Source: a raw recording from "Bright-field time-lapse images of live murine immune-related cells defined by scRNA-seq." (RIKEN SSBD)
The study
Single live mouse cells were filmed, then isolated by an automated cell picker and profiled by single-cell RNA sequencing, which gave each cell its type. One set covers three cell lines (T cell, leukemia, hematopoietic progenitor); the other covers primary blood T and B cells.

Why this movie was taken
It is one recording of many, made so that label-free images of live cells can be paired with a type defined by sequencing. This cell was assigned to the T cell line; the three lines were probably imaged as a mixture (inferred from the file name). No treatment, stimulus or control is recorded; medium, temperature and substrate are unknown. Greyscale bright field, one focal plane, 20x objective, no reporter: brightness is optical contrast and depends on focus. 30 frames, 1 min apart, 0 to 29 min. The field is a 32 x 32 µm crop, enlarged 4x (bicubic) from 100 x 100 px, so fine detail is limited (0.08 µm per displayed pixel, 0.32 µm originally). Contrast is fixed; no frames were dropped or averaged. The crop appears to be re-centred on the cell in each frame, so travel across the dish cannot be read.

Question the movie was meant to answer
What do the shape, outline and internal texture of this cell look like over 29 min, and do they change?

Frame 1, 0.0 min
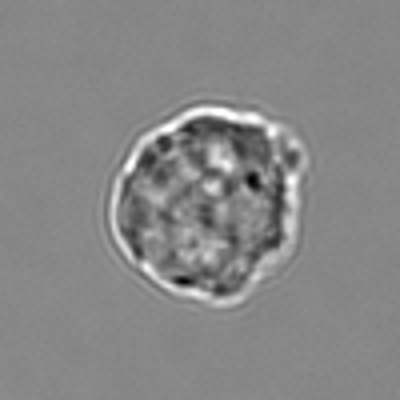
This is a single cell from a mouse T cell line, a proliferating lymphoid cell about 15 µm across, well above the 6–8 µm or so of a resting blood T cell, as expected of a cycling line. In lymphocytes generally, a large nucleus fills most of the cell, leaving a thin layer of cytoplasm with mitochondria, vesicles and lipid droplets. An actomyosin cortex under the membrane holds the cell round against internal pressure; where it weakens or detaches, blebs swell out, and where actin polymerises, ruffles or lamellae push forward. With no label, contrast comes from refractive index and focus, so the film asks how much of this cortical and organelle activity shows up in the outline and texture over 29 min.

At the start the cell is rounded, with no uropod or leading edge, so it is not polarised for migration. Its cortex is uneven, though: most of the margin is smooth and taut, while one side carries a small rounded protrusion and, further along, a pale, low-contrast fringe, probably a bleb and a thin ruffle. The interior is coarsely granular, with a few compact dark bodies that could be lipid droplets or dense vesicles. No nuclear border can be traced. The continuous edge and dense contents suggest an intact cell, but viability cannot be judged from one frame.

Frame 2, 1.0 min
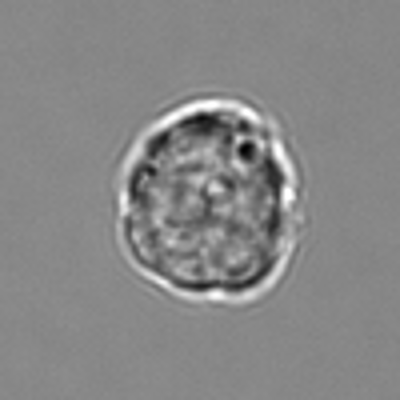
The cortex has smoothed itself within a minute: the small protrusion is gone from the margin, and the ruffle-like fringe beside it has shrunk to a faint patch lower on the same side. This fits a bleb being pulled back. In other cells, a new actin cortex forms under a bleb's bare membrane, and its contraction, probably by myosin, retracts it over roughly a minute or two [PMC4632591]. The cell could instead have rolled, carrying the protrusion out of profile, and the extensive change in internal texture makes some rotation or focus shift plausible.

The opposite tendency shows at one end, where the outline now has a shallow notch, perhaps local cortical contraction or a fold. One notch without a matching one across the cell is no evidence of a cleavage furrow.

A dense, round body with a bright surround now lies near the former bleb site. It may be the earlier compact dark body, displaced by about 2.5 µm, or another droplet or vesicle brought into focus; one-minute sampling cannot settle which.

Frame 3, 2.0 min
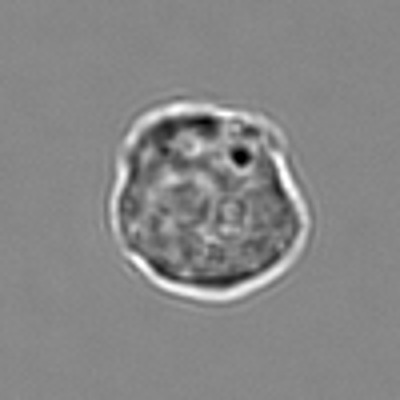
The cell is reshaping its cortex rather than just turning over. It has broadened slightly, from about 14.5 to 15.5 µm, at little change in length, and both flanks are now slightly flattened or dished below the end holding the dense body, leaving that end narrower than the opposite one. Uneven actomyosin tension could do this, pulling in the flanks while pressure pushes the softer margin outward. The faint ruffle has gone, and a smooth, bulging edge now occupies that side.

The end notch has filled out within a minute, so it was a passing fold or contraction, and nothing suggests a furrow. A pale, low-contrast bulge sits at the shoulder beside the dense body, probably a shallow bleb or thin ruffle.

The dense body has moved only about 0.6 µm, which argues against a large roll in this interval, though some tilt or focus change could still contribute to the altered texture. Its persistence suggests a discrete droplet or vesicle. The new asymmetry is too slight to call polarisation.

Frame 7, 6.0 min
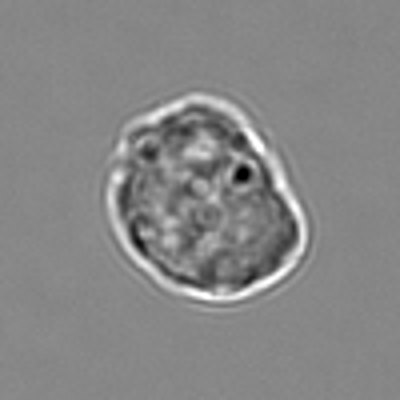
The cortex is cycling between contraction and release at different sites, without settling into a polarised shape. The flank opposite the dense body folded into a sharp notch at 3 min. By 4 min a small bleb projected there, by 5 min the area had become a broad bulge, and it is now nearly smooth. This order suggests local actomyosin contraction, then pressure pushing out weakened cortex, then cortical repair, though tilt could contribute. The other flank was dished when the notch formed but rounded by 4 min, so this was not a cleavage furrow.

The shoulder bulge beside the dense body was gone by 4 min; that flank has since flattened and the adjacent end narrowed, leaving a blunt, skewed outline.

The dense body has kept its place just inside the same flank, which argues against a large roll, although in the last minute it and the margin swung the same way by roughly 10–20°, probably a small turn of the whole cell. A pale round body, probably a vesicle or nucleolus, persists near the centre from 4 min. An arc bordering finer-grained contents at 3–4 min may have been the nuclear edge, but it is no longer traceable.

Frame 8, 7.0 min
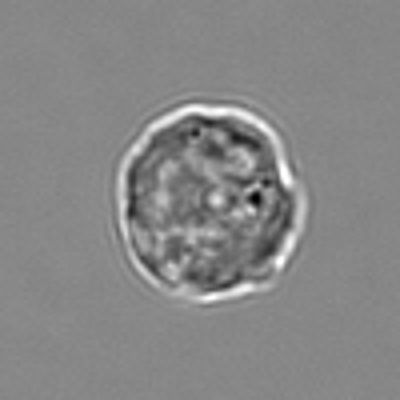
The cell has rounded up and turned while opening a new weak spot in its cortex. Its skewed outline is now nearly circular, about 15 by 16 µm, suggesting that tension has evened out around most of the margin. Beside the dense body, however, the flank that was flat now carries a shallow, low-contrast bulge about 6–7 µm wide, with a step at each end and a darker arc just inside it. This is probably a broad bleb, with membrane lifted off the old cortex, though a thin ruffle would look similar.

The contents have turned further in the direction of the smaller swing a minute ago. The dense body, the pale patch near the adjacent end and probably two small dark bodies have all shifted the same way around the centre, by roughly 25–40°. The outline matches its previous shape best after a similar turn of about 25°, so rotation of the whole cell is likelier than an interior turning under a fixed cortex, although the cell changed shape too much to be certain. The dense body's more angular profile and the brighter central body suggest some tilt or focus change too. There is no sign of polarisation or a furrow.

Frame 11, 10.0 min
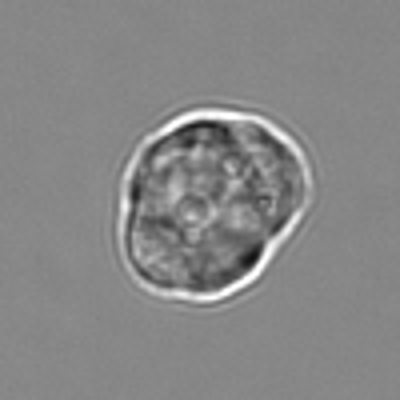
The cell has closed its broad bleb and then pulled the same stretch of cortex inward. By 8 min the edge beside the dense body had regained its sharp outline, leaving a pale fringe on the adjoining margin, while a second low-contrast bulge rose on the opposite flank. Both were gone by 9 min. The flank that had held the fringe then flattened, and is now dished, making the cell about 13 by 17 µm. Actomyosin rebuilt under the bleb probably kept contracting, while pressure rounded the neighbouring margin into a blunt lobe. The opposite flank has no matching notch, so this is neither a furrow nor clear polarisation.

The dense body split into two or three faint specks by 9 min, so it may be a granule cluster rather than the single droplet inferred earlier, although defocus could contribute. It has barely moved, while the central pale body, now ringed, appears about 2 µm farther away. If it is the same body, the contents have rearranged or tilted, not simply turned in plane.

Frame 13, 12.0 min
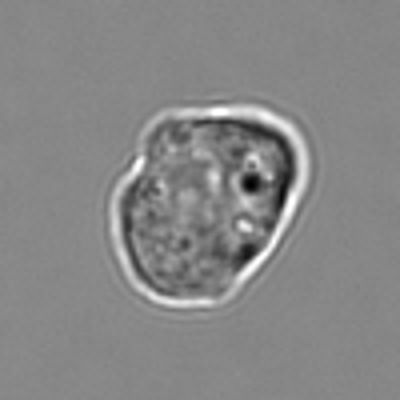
The cell pushed out a lobe and drew it back within about two minutes, while turning and forming a new contraction site across the cell. By 11 min the blunt lobe at the end of the dished flank had narrowed into a knob about 7 µm wide, with a step on each side. Contracting cortex at its base probably squeezed contents into softer cortex. By 12 min it had merged into a rounded shoulder, and the margin opposite the dense body had folded into a sharp notch beside a paler bulge, probably a bleb next to a contracted patch. The flank across from the notch is straight, not indented, so this again does not look like a furrow.

Between 11 and 12 min the cell's long axis and the dense body swung the same way, by about 20–25°, so the cell probably turned as a whole and carried the shrinking lobe with it. Weak attachment would allow this.

The dense body is one compact dark sphere again, so its speckled look at 9–10 min was probably defocus; a single droplet or vesicle now seems likelier than a granule cluster. The rest of the texture has changed and the central ringed body is no longer clear, so tilt or rolling probably accompanied the turn. An arc at 11 min resembled the possible nuclear edge seen earlier, but did not persist clearly.

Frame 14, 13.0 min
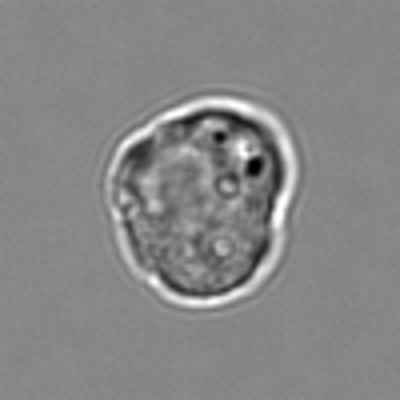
The cell has kept turning the same way while easing its sharp notch. Its long axis, outline and dense body have swung by a further 10–25°, making about 35–40° since 11 min, so whole-cell rotation now explains much of the apparent shift in contraction sites. The notch has probably been carried round with the margin, to where a pale, bright-flecked patch with only a slight indentation remains; cortical tension there seems to have eased, letting pressure refill the fold.

The straight flank below the dense body, also carried round, has become a rounded lobe with a shallow dent above it, and a small step has appeared on the far margin. Although these two indentations lie on roughly opposite flanks, they are shallow and offset; a division furrow would have to persist and deepen.

The contents have not simply followed the turn. The dense body moved about 1.3 µm, but a second compact dark body is now distinct nearby, and two pale, ringed bodies stand out, probably vesicles. If one is the bright body from 12 min, it has moved about 3.5 µm, too far for rotation alone, so tilt, focus change or internal flow contributes. With two similar ringed bodies visible, the earlier tracking of one "central" body is less secure.

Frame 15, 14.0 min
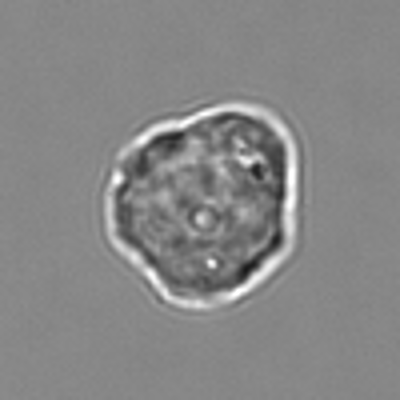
The cell's cortex now seems to be pulling in at several places at once, giving an angular outline with flattened stretches meeting at blunt corners. The dent below the dense body has almost filled into a straight flank, while the rounded lobe beneath it has flattened on its far side. Across the cell, the small step has merged into a longer, slightly dished edge, and a shallow notch has appeared on the margin to one side of the end nearest the dense body. Overall size is nearly unchanged, so contents were probably redistributed between contracted and softer patches. The 13 min dents did not deepen as a pair, which further weakens a furrow reading.

The dense body has moved only about 0.5 µm, but looks smaller and irregular, and its dark neighbour is no longer distinct; defocus is likelier than loss of either. One ringed body lies centrally and a compact bright spot sits nearer the far end. Either could be a vesicle seen at 13 min, but their identities cannot be matched.

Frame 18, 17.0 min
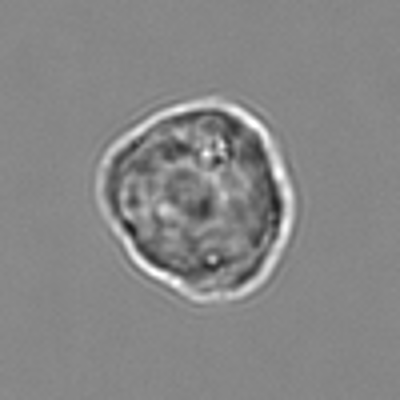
The cell's cortical activity has moved on again, and the whole cell now seems to have turned. The notch in the upper margin lasted until 16 min, then opened into a nearly straight edge. At 16 min a pale step and fringe lifted from the side away from the dense body, probably a small bleb, while the flank below it pulled inward. By 17 min the fringe had been absorbed into a blunt shoulder, leaving a roughly triangular outline with no persistent leading edge.

Between 16 and 17 min the dense body, the small bright body at the far end and probably the dent beside that end all shifted the same way, by about 25–30°. Because the margin seems to turn with the contents, whole-cell rotation fits better than internal flow, perhaps because the cell is only loosely attached.

From 15 min a rounded area about 4 µm across, partly edged by paler material, stays near the centre, possibly a nucleolus or nuclear fold. The central ringed body dimmed and vanished, so defocus probably contributes too.

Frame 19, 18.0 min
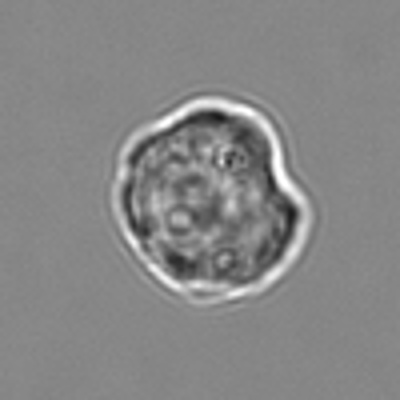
The cell has pulled in a new stretch of cortex without turning. The flank beside the dense body, nearly straight at 17 min, now folds into a notch about 1 µm deep, and the margin beyond it bulges as a blunt lobe. Local actomyosin contraction probably displaced contents into softer neighbouring cortex, since overall size is little changed. The dense body and the small bright body at the far end keep their positions relative to each other and to the cell, so the rotation seen a minute ago has paused and cannot explain the notch.

The opposite side has a shallow dish and a small step. The step lies roughly across from the notch, but neither has yet persisted as a furrow would. At the far end, a pale crescent about 4 µm wide lies outside a bright inner line, probably a shallow bleb or membrane fold.

A ringed body has appeared where a pale spot lay at 17 min, and the far-end body now looks ringed too. Both are probably vesicles, changed by focus rather than newly formed.

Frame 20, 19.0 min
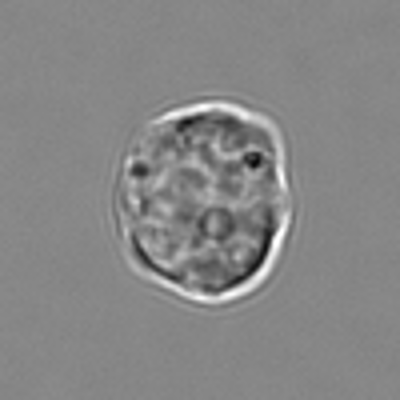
The cell has released its notch and withdrawn the lobe beyond it, probably while rolling about its long axis. The flank beside the dense body is nearly straight again, and the cell has narrowed from about 15.5 to 14 µm with little change in length. A notch gone within a minute further weakens the furrow reading.

The dense body and the central ringed body have moved about 2 and 3 µm toward that flank, the far-end vesicle perhaps 1 µm, and a second dark body now sits at the opposite margin. A roll would carry the upper contents one way and bring others into profile, though internal flow into the relaxed side is possible. It could also have turned the notch out of view.

Along the opposite flank the edge has become pale and broken, with a darker arc inside its lower part, probably a broad bleb or thin ruffle, unless rolling defocused it. The dense body is a single compact sphere again, supporting defocus as the cause of its speckled phases.

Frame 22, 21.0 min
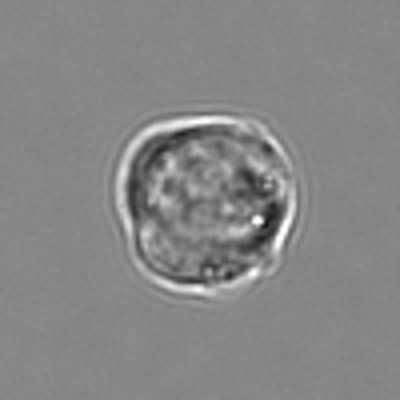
The cell inflated a broad bleb along one flank and reabsorbed it within about two minutes, supporting the 19 min bleb reading over pure defocus. At 20 min the pale, broken margin opposite the dense body had swelled into a sharp-edged lobe about 8–9 µm long, with an indentation at each end. Pressure probably filled weakened cortex between firmer patches, and recovering actomyosin then pulled it back. By 21 min that side is smooth except for a shallow dent, and the cell has shortened from about 16 to 14 µm into a rounded square. Its projected area is now about 14% smaller than at 18 min, after staying within a few per cent until then. The cell probably stands taller on the dish, drawn in by a more evenly tense cortex, rather than having lost volume, although defocused margins could exaggerate the drop.

Both dark bodies stayed within about 1 µm as the bleb grew, so rolling alone does not explain it. By 21 min neither can be identified securely. An intensely bright spot near the dense body's flank may be that droplet with focus-inverted contrast, or a vesicle displaced about 3 µm, so tilt probably contributed to the rounding.

A small pale step and fringe now lift from the far end, probably a new bleb. No paired furrow or lasting front has formed.

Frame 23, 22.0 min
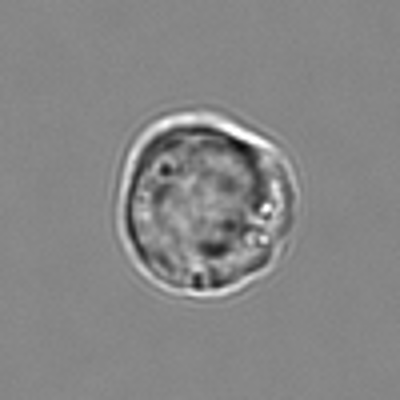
The cell has smoothed most of its cortex and concentrated its activity on the flank holding the bright spot. The shallow dent opposite has filled out, and the far-end fringe is gone, fitting a small bleb retracted within a minute. Above the active flank the margin is now straight and taut, probably a contracted patch. Next to it the edge has become a pale, low-contrast bulge about 7 µm long, probably a broad bleb or thin ruffle.

A dark arc lies up to about 2 µm inside that margin, with bright bodies and a streak around its lower end. A fresh bleb usually starts free of organelles, so the arc could be the nuclear edge with vesicle-rich cytoplasm beside it, rather than old cortex; focus leaves this open.

The bright spot moved only about 1 µm, if it is the same body, and a second now lies below it. A compact dark body has sharpened on the opposite side where a blurred patch lay, so refocusing or tilt probably contributes. No paired furrow has formed.

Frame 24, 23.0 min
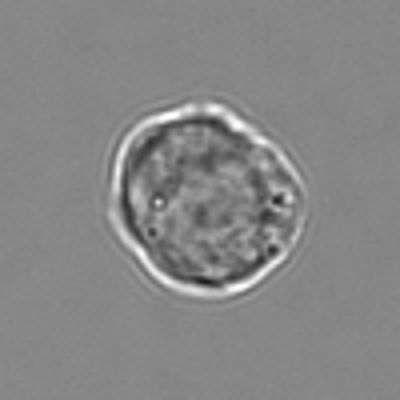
The cell has kept its bulge for a second minute and filled it with organelle-bearing cytoplasm, extending it into a blunt end and widening from about 14 to 15.5 µm. The step at its lower end has smoothed out, and two compact dark bodies now lie inside, within about 1 µm of the earlier bright spots. A dark arc still lies 3–4 µm inside the margin, with these bodies outside it. This favours a pocket of cytoplasm beside the nucleus, or a bleb since filled, over an organelle-free fresh bleb.

The bright spots are probably the same droplets or vesicles with contrast reversed by focus. On the opposite side, the dark body is gone and a bright, ringed one sits nearly 3 µm away; if it is the same, the two sides changed focus oppositely, suggesting tilt.

The taut upper margin has gained small steps, and a shallow dent has formed roughly across from it. Both are new and slight, so they do not establish a furrow.

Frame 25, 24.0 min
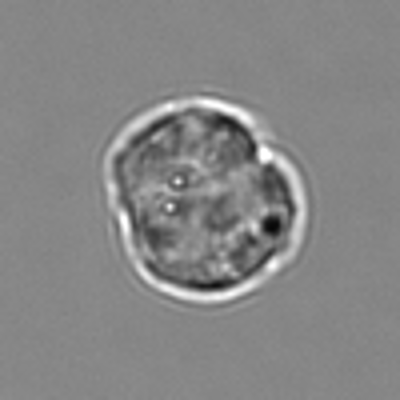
The cell has folded a tense stretch of cortex into a sharp notch while spreading back out. The margin that carried small steps at 23 min is now indented by roughly 1 µm, while the bulge below it has become a rounded, sharp-edged lobe. This fits local actomyosin contraction, with pressure pushing out the neighbouring cortex. The cell's projected area has also grown by about a fifth since 22 min, to slightly more than before it drew in at 19 min, so the rounded-up phase was brief; a flatter or less tense cell would show this without any gain in volume.

The organelles shifted the same way around the centre, by about 20–40°, but the margin does not clearly turn with them, so tilt or internal movement is as likely as whole-cell rotation. On the far side, two bright, ringed bodies keep a spacing of about 2 µm and lie over 2 µm from the earlier bright and dark pair. They are probably the same vesicles or droplets, one reversed in contrast by focus, and their approach to the centre suggests tilt. One large dark body now replaces two near the lobe; refocusing is as plausible as clustering.

A shallow indentation also lies roughly opposite the notch, but only the notch has deepened. A furrow remains unsupported, though less easily dismissed.

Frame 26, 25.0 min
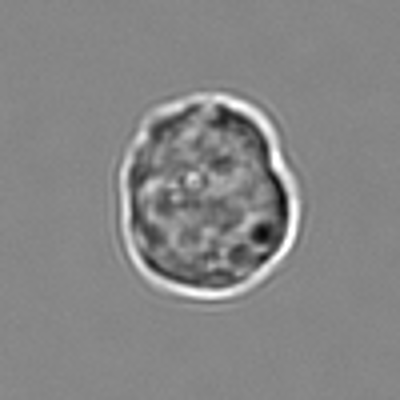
The cell has relaxed its sharp notch and drawn both flanks inward, narrowing from about 16 to 14 µm while its length barely changed. The notch is now a broad, shallow dent, and the lobe below it runs into a straight lower edge, as expected if local actomyosin tension eased and spread along the cortex. The dent on the far side has filled out; a small step now lies higher on that flank, beside a flattened stretch. The indentations did not persist or deepen as a pair, so the furrow reading weakens again.

The large dark body and the two bright vesicles or droplets each moved only about 1 µm, from opposite sides toward the middle, so the contents followed the narrowing rather than turning. The smaller projected area probably means a taller or slightly rolled cell, not lost volume.

A grey, round body is now distinct beside the dark one, perhaps the second body seen at 23 min. That makes its earlier disappearance look more like defocus than clustering, and the bright pair's blurring also suggests a focus change.

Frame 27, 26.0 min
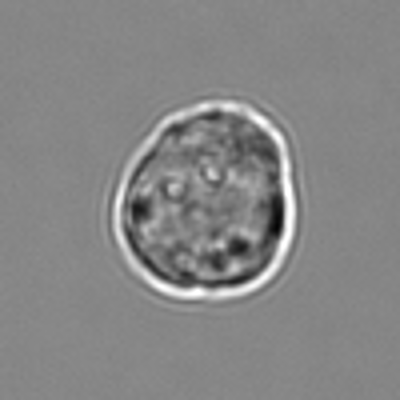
The cell has probably turned as a whole by about 15–20° while its cortex evened out. The two dark bodies moved together by about 2 µm and kept their spacing of just over 2 µm. A dark patch at the opposite margin and the dent above the dark bodies appear to have shifted the same way around the centre. This shared movement fits a loosely attached cell turning better than internal flow, and keeping the two bodies separate makes clustering at 24 min less likely still.

The turn is not purely in plane. The two bright, ringed bodies have spread from about 2 to over 3 µm apart, if they are the same pair, and the second is now sharper, so tilt, focus change or some internal rearrangement also contributes.

The dent has flattened to a slight inward curve, the small step opposite has merged into a long straight flank, and the lower edge has rounded out, as expected if cortical tension became more uniform. A tiny nick at that lower end is new. No furrow or leading edge has formed.

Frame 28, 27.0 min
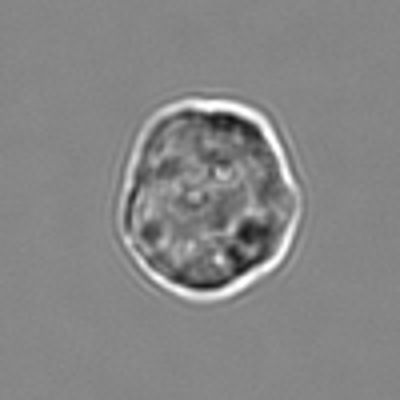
The cell has swung back while pushing out a new bulge beside the dark bodies, probably a bleb. The two dark bodies, the dark body on the far side and the margin all moved about 20° around the centre, opposite to the turn of the minute before, leaving the outline almost as it stood at 25 min. Such rocking suits a loosely tethered cell nudged by uneven cortical forces or by the medium better than steady rolling.

The bulge's edge is pale and low in contrast for about 3 µm, with a step at its upper end and even grey contents where a dark patch lay against the margin. Pressure probably lifted membrane there from weakened cortex, although a thin ruffle would look similar. The lower flank next to it is slightly dished and the upper flank straight and taut, as if firmer, contracted cortex borders the soft patch.

The line joining the two ringed bodies turned by the same 20° or so, but the pair also slid together by about 1.5–2 µm, so tilt or internal flow contributes.

The nick at the lower end is gone, either filled out or carried into the new dished stretch. A shallow dent now marks the upper end. Overall size is nearly unchanged, and these isolated dents do not make a furrow.

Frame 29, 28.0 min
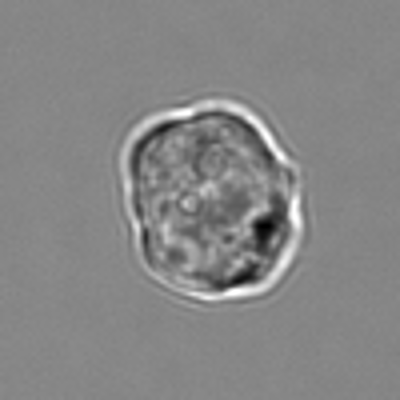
The cell has kept turning the same way, by roughly 10–30°, while shrinking its new bulge. The far-side dark body moved nearly 3 µm around the centre, the large one beside the bulge just over 1 µm, and the upper-end dent and bulge site appear to have followed. Margin and contents moving together strengthen the case for whole-cell rotation. The lower ringed body now fits too, since it lies near the axis and moved under 1 µm. The other has given way to a larger, faint circle, so tilt or focus change persists.

The bulge is now a small, pale, angular step with slightly dished margin below it. Partial bleb retraction by recovering actomyosin is probable, although a folding ruffle could look alike. The second dark body is no longer separate, perhaps overlapping the first.

The opposite flank has a clearer shallow dent, probably carried round and deepened slightly. With indentations at several sites and overall size nearly unchanged, this is scattered cortical contraction, not a furrow.

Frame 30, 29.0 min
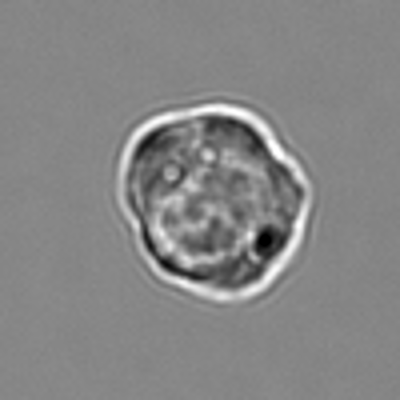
The cell has refilled its shrunken bulge instead of completing its retraction. The small, angular step beside the dark body is now a broader, sharp-edged shoulder below a shallow notch, probably because pressure pushed contents into cortex that was still soft. The upper-end dent has nearly straightened, but the opposite dent has stayed in place. The margin therefore does not show the continued turn, while the contents shifted unequally, suggesting tilt, focus change or internal flow.

Coarsely mottled contents now fill a rounded area about 8–9 µm across, partly bordered by a broken pale rim. This is probably the nucleus with chromatin or nucleoli, though one focal plane cannot prove it. The two ringed vesicles or droplets and the compact dark body lie outside the rim, as cytoplasmic organelles would. The faint circle at 28 min was probably one of these vesicles out of focus.

Over 29 min, the cell repeatedly reshaped its cortex without dividing or establishing a lasting front.

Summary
This rounded mouse T-line cell is shaped by an actomyosin cortex resisting internal pressure. In other cells, pressure inflates blebs where cortex weakens, and a rebuilt cortex, probably pulled by myosin, retracts them within a minute or two [PMC4632591]; similar cycles probably explain this movie, although neither actin nor myosin was labelled. A small protrusion present at 0 min was gone by 1 min. A broad bulge at 7 min gave way to a dished flank by 10 min, and a knob at 11 min merged into a shoulder by 12 min. A notch at 18 min had opened by 19 min, and a flank lobe swelled at 20 min and was gone by 21 min. A bulge at 22–23 min took in organelle-bearing cytoplasm, a sharp notch formed at 24 min and relaxed by 25 min, and a last bulge from 27 min shrank and then refilled by 29 min. Contents and margin also turned together at 6–7, 11–13 and 17 min, then one way at 26 min and back at 27–28 min, suggesting a loosely attached cell that rocks rather than rolls steadily. Diameters stayed roughly 13–17 µm. The projected area was steady to within a few per cent until 18 min, fell about 14% by 21–22 min and recovered by 24 min, probably as the cell briefly stood taller, though focus could contribute. There was no division or lasting front.

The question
The movie answers this partly. Shape and outline are clear: the cell stays rounded, but its margin changes almost every minute through shallow bulges, notches and flattened stretches, some of them carried round as the cell turns. The frames at 0, 10, 18, 24 and 29 min show this well. Internal texture is coarsely granular throughout, with compact dark bodies and pale ringed ones that are probably droplets or vesicles. It changes, but single-plane focus, tilt and rotation cannot be fully separated from real rearrangement, and identities are often lost between frames. The nucleus is only probable, best seen at 29 min. One cell cannot show which features are typical of its type; of three other T-line recordings examined, one cell stays nearly circular and smooth, while the other two carry small protrusions and keep reshaping.

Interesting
1. Cortical bulges and notches usually last one or two minutes, near the limit of one-minute sampling, and change site. This could be spontaneous contractility in an unpolarised, weakly adherent cell, or stress or early apoptosis. Weak cortical actin is another possibility: reducing Arp3 in primary mouse T cells lowers cortical tension and favours blebbing [PMC7028084]. I am confident of the shape changes, moderately of blebbing. Faster imaging with F-actin and myosin reporters, myosin or ROCK inhibition, and annexin V would test this.

2. Contents and margin turn together by about 20–40° at 7, 11–13 and 17 min, and the turn of about 20° at 26 min is undone at 27 min. Weak attachment, with passive drift or uneven cortical forces, could explain it; the reversal argues against steady rolling in one direction. Confidence is moderate to high for 17 and 26–28 min and lower for 7 and 11–13 min, because shape change and tilt contribute. Three-dimensional imaging of surface beads and a nuclear dye, on adhesive (ICAM-1) and non-adhesive surfaces, would separate rotation from internal flow.

3. At 29 min the mottled region spans 8–9 µm, with the ringed and dark bodies outside it. If it is the nucleus, it fills only about a third of the projected area, leaving more cytoplasm than my first note assumed. Confidence is low to moderate, since the plane may miss its widest section. Hoechst, BODIPY and LysoTracker with z-stacks would identify the structures.

